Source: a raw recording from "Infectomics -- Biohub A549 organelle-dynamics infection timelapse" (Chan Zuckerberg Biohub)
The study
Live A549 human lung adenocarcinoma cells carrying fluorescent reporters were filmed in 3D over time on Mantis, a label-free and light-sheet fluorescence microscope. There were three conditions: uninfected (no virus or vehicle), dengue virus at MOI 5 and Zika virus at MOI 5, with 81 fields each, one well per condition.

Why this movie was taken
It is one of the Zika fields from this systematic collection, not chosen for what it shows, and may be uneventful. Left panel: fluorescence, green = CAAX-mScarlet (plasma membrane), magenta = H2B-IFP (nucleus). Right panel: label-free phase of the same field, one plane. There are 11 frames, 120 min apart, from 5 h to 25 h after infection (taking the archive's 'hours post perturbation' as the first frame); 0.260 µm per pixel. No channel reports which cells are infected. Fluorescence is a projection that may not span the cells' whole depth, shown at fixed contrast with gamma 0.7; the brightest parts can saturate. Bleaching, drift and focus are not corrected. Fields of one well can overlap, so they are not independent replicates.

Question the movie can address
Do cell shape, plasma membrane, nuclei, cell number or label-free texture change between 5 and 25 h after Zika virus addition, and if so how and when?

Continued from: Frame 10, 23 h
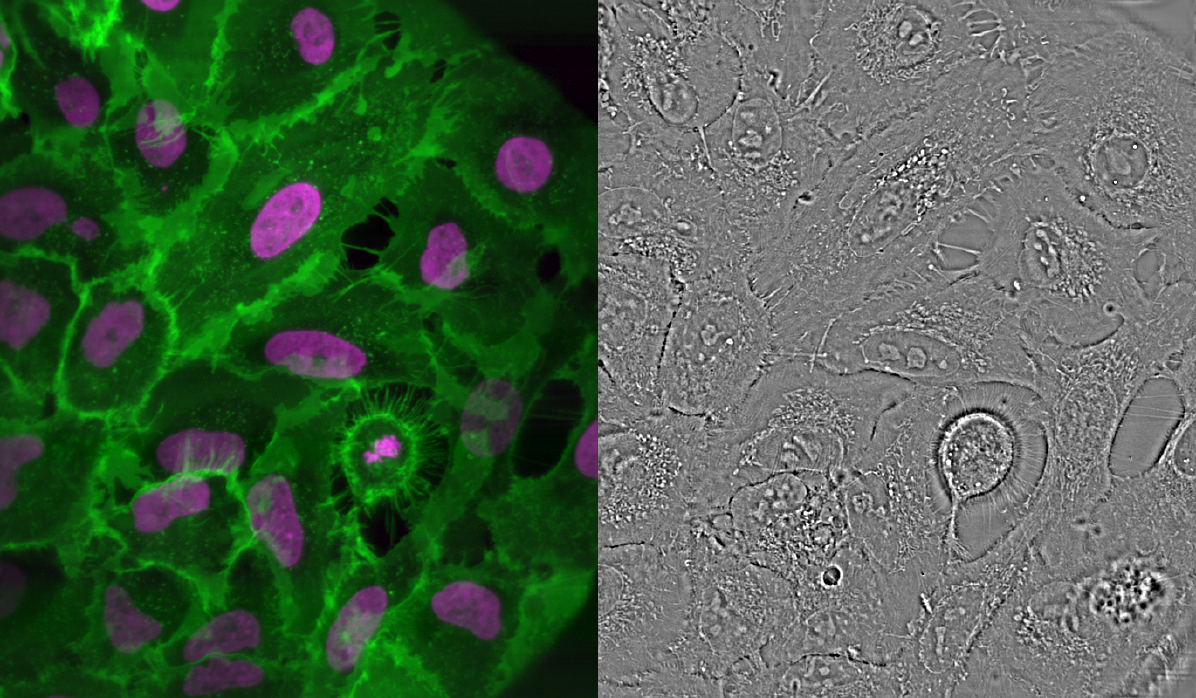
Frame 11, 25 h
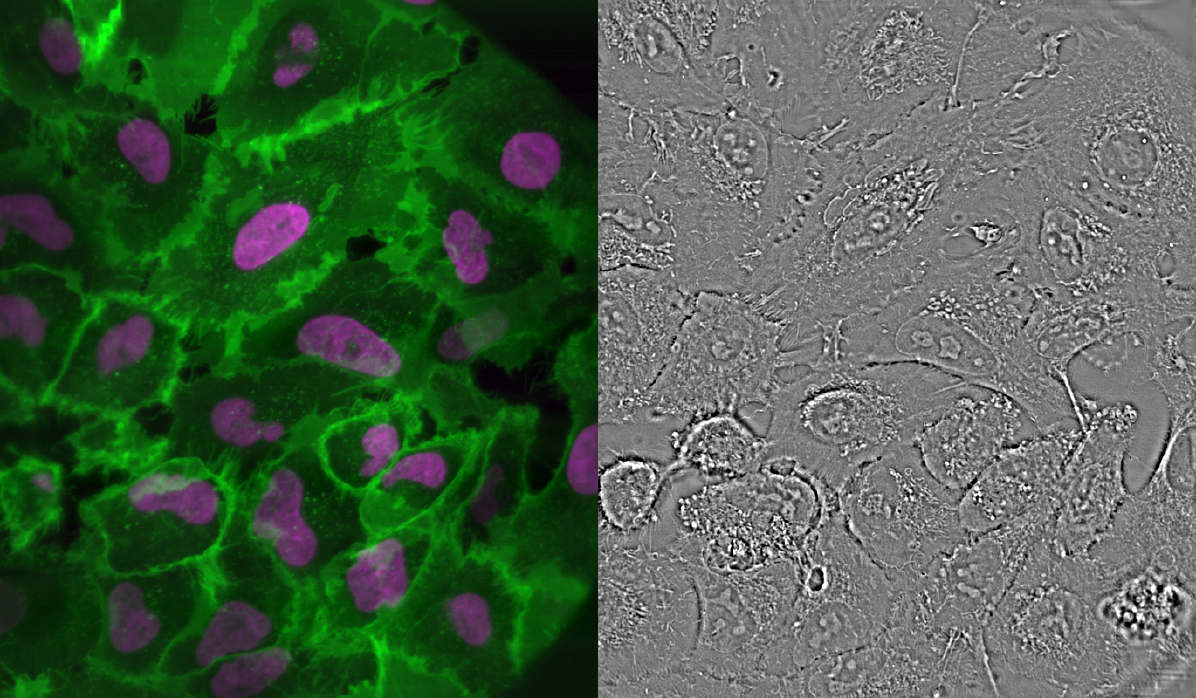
Some cells at the left are now pulling off the substrate while others finish dividing. Two compact refractile bodies joined by a thin strand have appeared at the left edge, where a flat cell with a full-sized nucleus lay at 23 h; only a small H2B remnant is visible in one. Dying or detaching cells fit this best, because late daughters should carry bright compact H2B, though chromatin above the imaged depth is possible. Beside them a cell has a smooth, raised outline packed with phase-bright granules, and dark openings separate them. In other work A549 layers given Zika begin losing impedance through rounding at about 24 h (PMC9431523), so the timing fits, but no marker shows that these cells are infected.

The cell rounded at 23 h has almost certainly completed mitosis: two daughters with decondensed, irregular nuclei lie either side of a CAAX border. The hole beside the broad cell is shrinking again, while the gap beside the dim nucleus has roughly doubled.

Several nuclei are more deformed; the uppermost is nearly split and a lower-central one is notched with a small side lobe. Zika replication vesicles cluster beside the nucleus in A549 cells (PMC13288479) and could press on it, but crowding could too, and uninfected fields also hold lobed nuclei. The small H2B body at the left is no longer separate, favouring a lobe. Most cells remain spread, so infection remains unproven.

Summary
These A549 cells form a mobile, incomplete epithelial sheet. Cells migrate, spread CAAX-rich edges, pull apart along fibres and meet again. From 5 to 13 h the system mostly rearranged: gaps closed and reopened, and the broad cell advanced (11 h) and contracted around its organelles (13 h); its nucleus re-lengthened by 15 h, but the CAAX-poor zone around it stayed sharp until 17 h. Nuclei moved by up to about 26 µm between frames without evident mitosis.

From 15 h proliferation joined migration. Condensed H2B marked dividing cells at 15, 19, 21 and 23 h; new nuclear pairs at 17 and 19 h implied two or three divisions missed between frames. Rounding pulled cells off their footprints, probably through loss of adhesion, and the presumed daughters respread and helped close gaps, nearly sealing the largest at 21 h before holes reopened at 23 h.

At 19 h a refractile cluster replaced the field's largest nucleus, probably a cell death. By 25 h the sheet was crowded, several nuclei were notched or lobed, and at the left two linked refractile bodies and a raised, granular cell had appeared. Most cells stayed spread.

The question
The movie partly answers it. Shape and plasma membrane changed continually, mainly by migration, mitosis and respreading (5, 11, 15, 21 h), with local retraction only at the end. Visible nuclei fell from roughly 22 at 5 h to 17–18 at 11–15 h, then rose to about 25 at 25 h; division contributed, but cells also crossed the field edges. Notched and lobed nuclei were present from 5 h and were more common late. H2B dimmed by almost half, as it did in uninfected fields, so bleaching is the likely cause. Label-free texture changed late: strongly contrasted phase structure covered about 1–2% of the field until 17 h, 3–4% at 19–23 h and 7% at 25 h. It reached 10–13% in two other Zika fields but only 1–3% in three uninfected ones. That fits the onset of rounding near 24 h reported for Zika-infected A549 cells (PMC9431523). With one well per condition and no infection marker, Zika is a plausible cause, not a demonstrated one.

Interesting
1. The late rise in refractile, rounded and granular material is the best candidate for a viral effect. I am fairly sure it occurs here and in two sister fields, where one shows fragmented H2B at 25 h, but unsure of the cause: density differs between fields and one uninfected field also holds a persistent refractile cluster. Filming beyond 25 h with a caspase reporter, then staining for viral NS3, would test it.

2. Mitoses were evident here only from 15 h, but this is probably chance: two other Zika fields show mitotic cells at 5 or 7 h, so there is no well-wide lag. I am confident of the late divisions. Ten-minute imaging with a cell-cycle reporter, across matched uninfected and Zika fields, would give true rates.

3. Nuclei grew more irregular, from 2 of 32 outlines at 5–9 h to 9 of 48 at 21–25 h, against 12 of 100 late outlines in uninfected fields. Touching nuclei are sometimes counted as one, so my confidence in a viral contribution is low. Scoring 3D nuclear shape against local density, then staining the same cells for lamin, ER and double-stranded RNA, would separate crowding, faulty division and viral membranes.

4. The broad cell's CAAX puncta, prominent through 17 h, lost about half their contrast by 25 h, while phase granules persisted. The surrounding CAAX signal dimmed almost as much, so bleaching probably explains most of it. Rab11 and LAMP1 labels, with bleaching-corrected 3D tracking in both conditions, would tell.

